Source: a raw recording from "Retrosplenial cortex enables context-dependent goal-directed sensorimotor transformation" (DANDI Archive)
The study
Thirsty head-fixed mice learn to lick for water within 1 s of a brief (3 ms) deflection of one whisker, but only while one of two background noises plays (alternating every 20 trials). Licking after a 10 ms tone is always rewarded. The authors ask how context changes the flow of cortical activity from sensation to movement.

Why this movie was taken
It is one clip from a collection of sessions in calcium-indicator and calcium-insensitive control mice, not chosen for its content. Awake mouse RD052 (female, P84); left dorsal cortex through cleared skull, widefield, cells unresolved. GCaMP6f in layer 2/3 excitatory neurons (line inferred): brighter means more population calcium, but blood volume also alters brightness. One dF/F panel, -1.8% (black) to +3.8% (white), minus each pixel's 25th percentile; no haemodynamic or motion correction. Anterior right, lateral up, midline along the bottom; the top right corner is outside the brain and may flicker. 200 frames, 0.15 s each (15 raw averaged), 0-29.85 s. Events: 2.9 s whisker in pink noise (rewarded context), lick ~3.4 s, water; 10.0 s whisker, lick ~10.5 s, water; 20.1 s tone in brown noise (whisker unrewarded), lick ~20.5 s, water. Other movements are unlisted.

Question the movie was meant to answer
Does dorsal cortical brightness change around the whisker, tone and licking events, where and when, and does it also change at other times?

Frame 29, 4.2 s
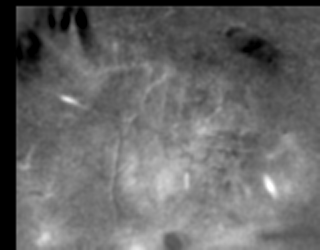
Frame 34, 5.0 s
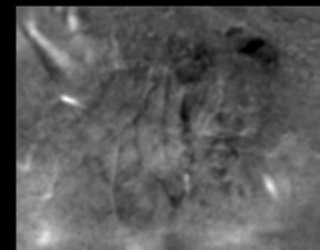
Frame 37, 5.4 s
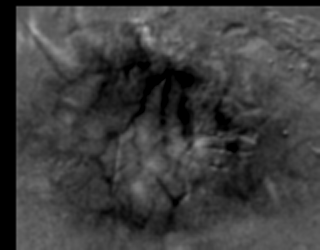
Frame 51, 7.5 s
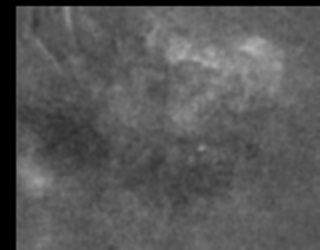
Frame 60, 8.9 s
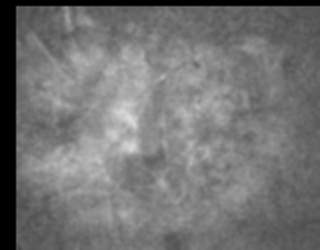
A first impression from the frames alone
Activity repeatedly moves from a central to a posteromedial site as movement displacement relaxes. Seen: the patch appears at 3.6-3.9, 15.9-16.2, 21.0 and 28.8-28.9 s, faintly at 11.4 s, mostly when ridges are weak. It occurs with and without cues. At 3.6-4.1 s the central and posteromedial sites change in opposite directions, which uniform displacement or blood cannot easily do. Inference: an initial orofacial or forelimb phase may be followed by limb or trunk movement or feedback, such as postural recovery.

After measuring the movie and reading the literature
Two bright cortical sites sometimes exchange in turn
Four times in 30 s, the brightest patch in one head-fixed mouse's cortex jumped about 1 mm towards a probable hind-limb area, but this order was no longer clear across mice once head-movement effects were removed.

The test that matters most went against a general rule. As supplied, jumps of the brightest point from a central to a posteromedial site outnumber the reverse 19 to 6 over five GCaMP clips from four mice. After the time courses of the moving vessel texture are regressed out, the count is 18 to 14, and 4 to 6 in the three other mice. Regression can also remove real activity tied to movement, so the order is unproven, not disproved. True registration, limb video and area mapping could not be done.

What is seen in this movie is real but narrower. Two compact sites lie about 1 mm apart. Four times, at 3.6, 16.05, 20.85 and 28.8 s, the maximum jumps from the central to the posteromedial site in one 0.15 s frame, while the first dims by 0.3-0.6% and the second brightens by 0.2-0.7%. One jump goes the other way. Such opposite steps are no commoner than between random pairs of points. The posteromedial rises mostly survive regression.

The first reader's account needs correction. At 3.75-4.05 s both sites mainly fall together, with the display clipped. The 11.4 s event is mostly central dimming. The posteromedial patch also flashes without an immediately preceding central spot at 8.1, 22.95 and 24.45 s, and only 4 of its 11 peaks follow a central peak, not beyond chance. The link with relaxing displacement is not a rule.

Could processing have made it? Averaging to 0.15 s can turn a fast wave into a jump. The absent motion and blood corrections could bias the order: in GFP the central site darkens first. The excerpt is 30 s and the coordinates were chosen from it, although shifting them never reversed the unregressed bias (200 of 200). None of these readily makes a compact bright spot in still frames. The GFP clip has no jump, but its central site was never brightest, so it says little about order; the tracker recovered 11 or 18 of 19 synthetic jumps there.

The sites fall near forelimb and hindlimb S1 by atlas distance; this identity, the cause and the mechanism are untested. Ordinary limb and trunk movement is the likeliest source. The nearest opened paper, PMC7332290, already shows hindlimb-cortex calcium covarying with hindlimb movement in a lick task. The source paper's passages do not treat limb areas. What remains new is a tendency in mouse RD052 alone: 13 to 5 jumps as supplied, 14 to 8 after regression.

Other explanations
1. Displacement or glare changing which spot looks brightest, hence the apparent order (about 40% as a main contributor to the order; about 5% for the PM spots themselves). For: the order fades with regression; ridges and glare accompany jumps. Against for the spots: 8.1 and 24.45 s are nearly ridge-free; PM contrast change correlates with motion change only 0.13 here, 0.60 in GFP, though 0.44 and 0.47 in RD044 and RD041.
2. Blood (about 15% contributor to order). For: no haemodynamic correction; in GFP, C darkens before PM, so PM-minus-C drifts positive there too. Against: no compact +0.5% rise in 0.15 s in GFP.
3. Spontaneous intracortical spread (about 15%). For: uncued and in still frames. Against: the maximum jumps instead of sweeping, although 0.15 s bins could hide a wave.
4. Selection by the reader. Partly true: coordinates and events were chosen from the main movie, PM-alone flashes were left out, and the pairing there is not beyond chance (p = 0.14).

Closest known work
Nearest: PMC7332290 (opened, passages): head-fixed GCaMP lick task; licking bouts come with orofacial, hindlimb and whisker movement, and hindlimb-cortex calcium covaries with filmed hindlimb movement. Same: limb-cortex activity around licking. Different, and all that is left as new: an exchange between two sites within a bout, shown here without limb video and not robust across mice.
PMC10986998 (opened, passages): forelimb and hindlimb S1 best separate moving from resting; no order within bouts in passages read.
PMC8285666 (opened, passages): limb/trunk areas rise in the delay before licking; tdTomato control; averaged and slow.
PMC5328594 (opened, passages): FLS1 and HLS1 as separate areas in spontaneous and spike-triggered maps.
PMC10097678 (abstract only): forelimb proprioception map.

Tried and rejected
Order as a general rule: rejected after regression, 18 v 14 in total and 4 v 6 outside RD052. Peak pairing: p = 0.14 main, 0.033 RD052 b, below 0.01 RD049, 0.033 RD044, 0.27 RD041, but GFP also passed with 2 of 3 slow peaks. In RD052 b, RD049, RD044 and RD041, C peaks also followed PM peaks (4, 2, 2, 2). Lag correlation: inside sham in most clips. Reader's proposed tests: registration impossible on dF/F, regression substituted; limb video and area mapping unavailable; GFP, one clip only. Duplicate frames: none.

